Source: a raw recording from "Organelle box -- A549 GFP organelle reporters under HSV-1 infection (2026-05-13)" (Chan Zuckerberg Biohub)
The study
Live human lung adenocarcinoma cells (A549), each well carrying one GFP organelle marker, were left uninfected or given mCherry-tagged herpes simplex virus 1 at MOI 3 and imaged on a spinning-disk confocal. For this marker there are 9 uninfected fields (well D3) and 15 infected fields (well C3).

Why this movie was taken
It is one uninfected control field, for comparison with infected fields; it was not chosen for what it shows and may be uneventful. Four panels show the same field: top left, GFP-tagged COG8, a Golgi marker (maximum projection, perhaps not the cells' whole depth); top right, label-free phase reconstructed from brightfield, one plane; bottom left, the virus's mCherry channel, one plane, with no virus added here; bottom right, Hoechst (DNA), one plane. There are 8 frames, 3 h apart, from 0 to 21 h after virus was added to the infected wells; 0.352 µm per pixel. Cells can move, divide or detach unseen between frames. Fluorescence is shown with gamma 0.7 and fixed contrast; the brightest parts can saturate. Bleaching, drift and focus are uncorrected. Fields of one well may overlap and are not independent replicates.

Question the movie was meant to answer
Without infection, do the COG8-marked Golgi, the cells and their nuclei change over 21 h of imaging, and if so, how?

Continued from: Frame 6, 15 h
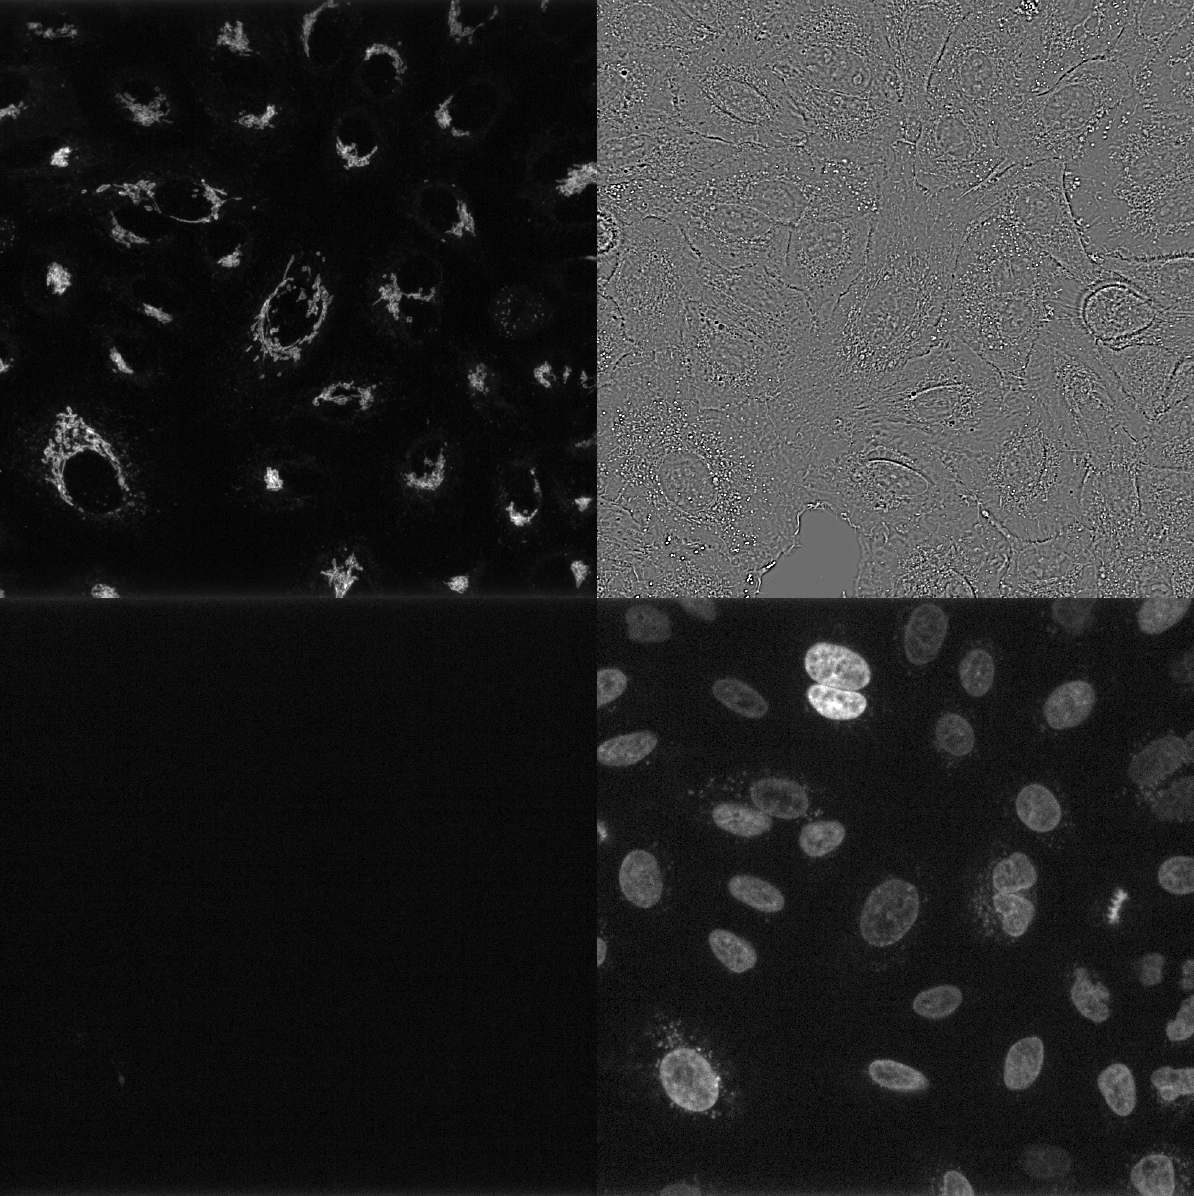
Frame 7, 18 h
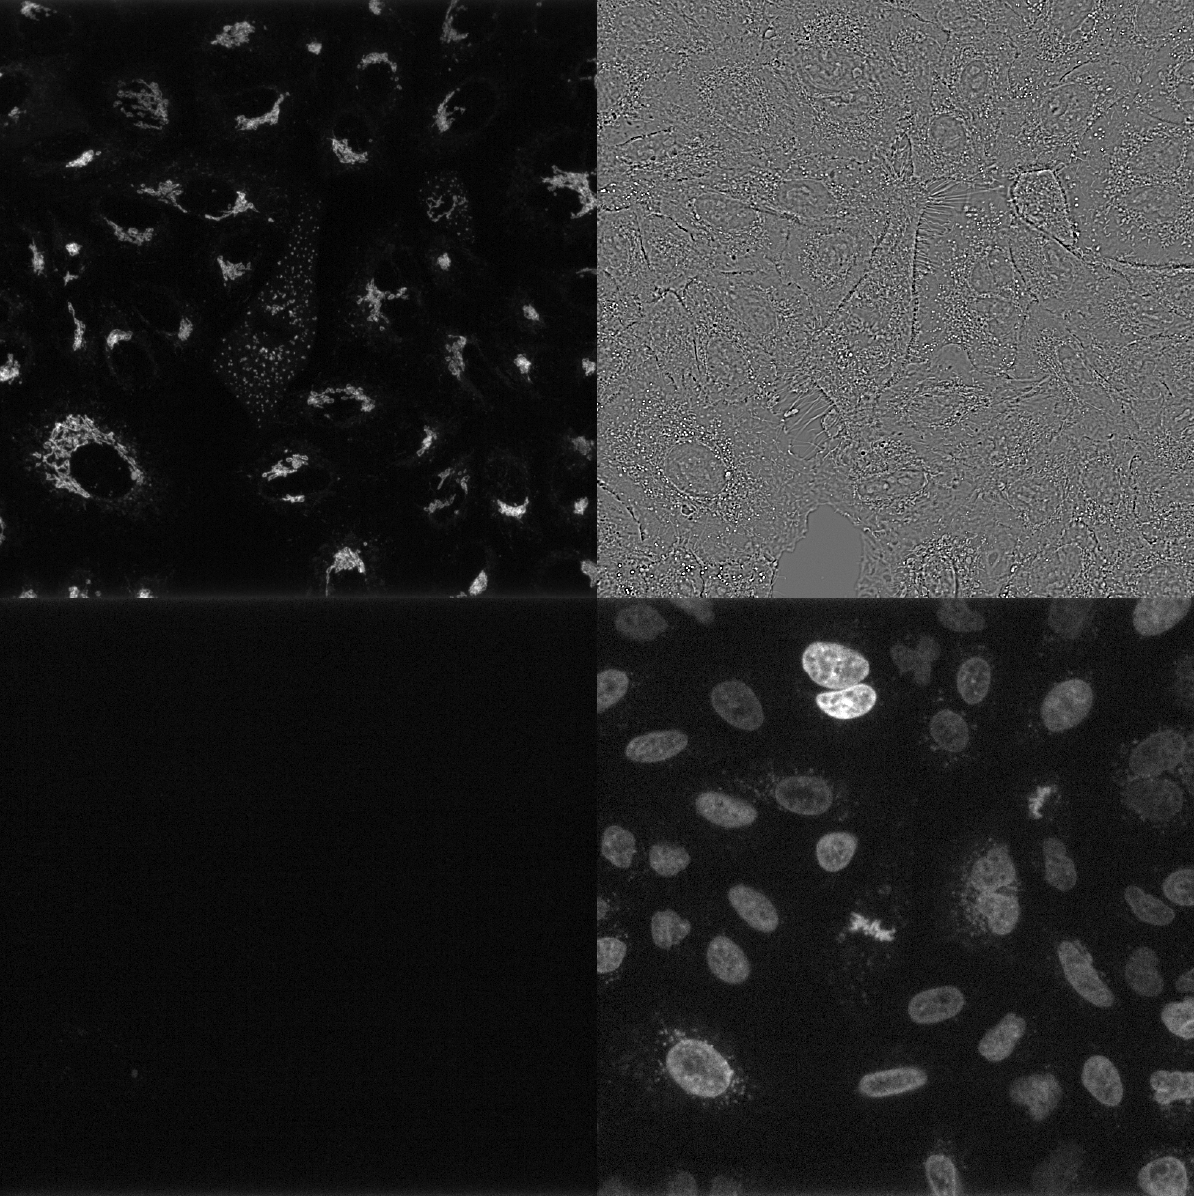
Mitosis has now overtaken the spread cell. Its large nucleus has become a ragged metaphase plate, and the COG8 strands that encircled it at 15 h are discrete puncta throughout a still-elongated cell body. This order, loosening first and full breakup with the chromosome plate, strengthens the reading of the 15 h change as G2 unlinking before division. The cell is pulling in its margins, leaving fine, taut processes, probably retraction fibres, that still anchor it to the substrate. Another metaphase cell, above and to one side, has drawn into an angular shape. Its COG8 remains as clustered short fragments, so its Golgi breakup is probably less advanced.

The cell in metaphase at 15 h has probably divided, leaving two nuclei on either side of its former plate, with compact COG8 clumps nearby. Several other single nuclei have been replaced by smaller, sometimes lobed pairs, consistent with unseen divisions. The giant cell keeps its Golgi web, and mCherry shows no gain. Uninfected cells are therefore still proliferating at 18 h.

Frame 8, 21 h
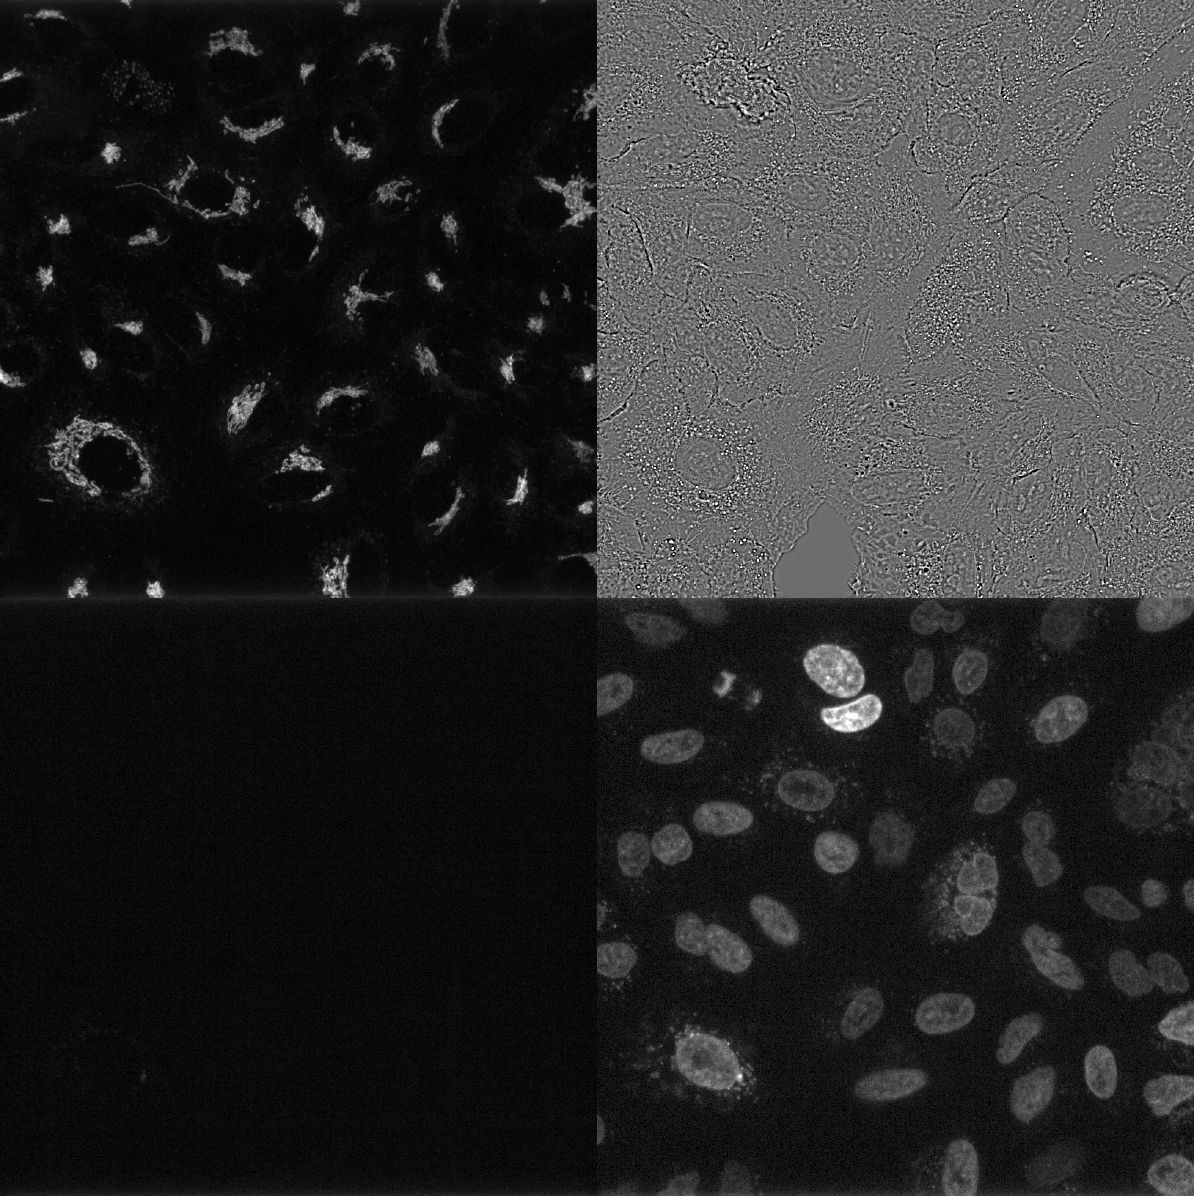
The spread cell has probably finished dividing, and its daughters have rebuilt their Golgi. Its metaphase plate and scattered COG8 puncta are gone, replaced by two interphase nuclei about 60 µm apart along the former cell's long axis, each with a gathered ribbon. Each nucleus carries a bit less than half the Hoechst signal its mother had at 15 h, as expected of sisters. The other metaphase cell has also probably yielded two small nuclei with compact Golgi, so its coarser COG8 fragments did not prevent recovery.

A third cell is now in anaphase or telophase, with two separating chromosome masses in a rounded, ruffled body. Its COG8 strands, already spread over an enlarged nucleus at 18 h, have become dim puncta, suggesting loosening before mitotic breakup. A fourth, near the edge of the field, has probably just divided: its body is still rounded around a small nucleus flanked by two small COG8 pieces, so its Golgi is already partly regathered.

One interphase ring now sends out a long, thin COG8-positive process, perhaps a Golgi tubule. The multilobed nucleus again shows at least three lobes, so merging by 12 h was less likely than lobes lying out of plane. The giant cell's Golgi persists, without appreciable mCherry gain. Over 21 h, Golgi dispersal in this field mostly accompanied division and reversed, while interphase ribbons kept remodelling.

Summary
COG8 marks a Golgi that interphase cells usually gather beside the nucleus, probably by microtubule transport, and break up at mitosis so daughters can inherit it. At 0 h one metaphase cell had scattered COG8 puncta; by 3 h its probable daughters had regathered Golgi, with one cluster still coarse. More divisions finished by 6 h, some with breakup and recovery unseen between frames. No mitosis was visible at 9 or 12 h, yet interphase ribbons opened, closed and shifted around their nuclei. Mitosis resumed at 15 h and continued to 21 h. The spread cell kept a one-sided ribbon through 12 h while its lamella crossed the gap, surrounded its nucleus with loosened strands at 15 h, reached metaphase at 18 h and probably left two daughters with compact Golgi by 21 h. Visible nuclei rose from roughly 25 to at least 50, partly perhaps by entry from outside the field. Cell-free area fell from about 6,900 to 640 µm² by 12 h, then changed little.

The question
Yes, uninfected cells change: they divide, spread and remodel their Golgi. Breakup into puncta or short fragments accompanied mitosis (0, 3, 15, 18 and 21 h) and was followed by compact Golgi in probable daughters. Milder loosening also occurred without visible division, as in the giant cell (loose at 0–3 h, joined at 6 h, loose again at 9–12 h) and the ring that opened by 15 h. Most interphase Golgi remained gathered at 21 h, with no spreading mCherry gain and no clear wave of death. Total COG8 signal fell by about a fifth, which may be bleaching. Two other fields of this well also roughly doubled their nuclei, closed their gaps and kept gathered Golgi, with COG8 falling by a fifth or less. In one infected field, by contrast, Golgi in most cells became scattered blobs, total COG8 fell by about 70%, mCherry filled most cells and gaps stayed open. The movie answers the question clearly for this field, and those two fields support it for the well; but lineages are inferred across 3 h gaps, and there is no unimaged control to separate imaging effects.

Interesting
1. The spread cell's ribbon loosened around its nucleus at least one frame before metaphase (15 to 18 h), after the nucleus had grown from about 315 µm² at 3 h to 400. This could be G2 unlinking, which in other work is controlled through MEK1 and JNK2 acting on GRASP55 and GRASP65 (PMC9263219); confidence is moderate. Minute-scale imaging with a FUCCI or PCNA reporter could time it, and MEK or JNK inhibition could test its control.

2. One cell with a multilobed nucleus survived from 0 to 21 h without visible division, and its Golgi entered the cleft between lobes from 12 h. Another cell, entering at the edge by 6 h, seems to hold at least two nuclei around one shared Golgi. Survival of the first is fairly certain; its origin in faulty mitosis, centrosome placement in the cleft, and true multinucleation of the second are guesses. They matter because multinucleate cells should not be credited to virus without this baseline. Z-stacks with lamin, membrane and centrosome labels, plus earlier lineage tracking, could test these.

3. Perinuclear Hoechst-channel specks became more evident, from about 12 detected at 0 h to 200 at 21 h, especially around the giant, multilobed and ringed-Golgi cells. They also rose in the two other uninfected fields, so no virus is needed. They could be dye in lysosomes, autofluorescent granules or cytoplasmic DNA. The increase is fairly clear, though focus may contribute; their identity is unknown. Dye-free controls, LysoTracker and DNA antibodies would distinguish these.

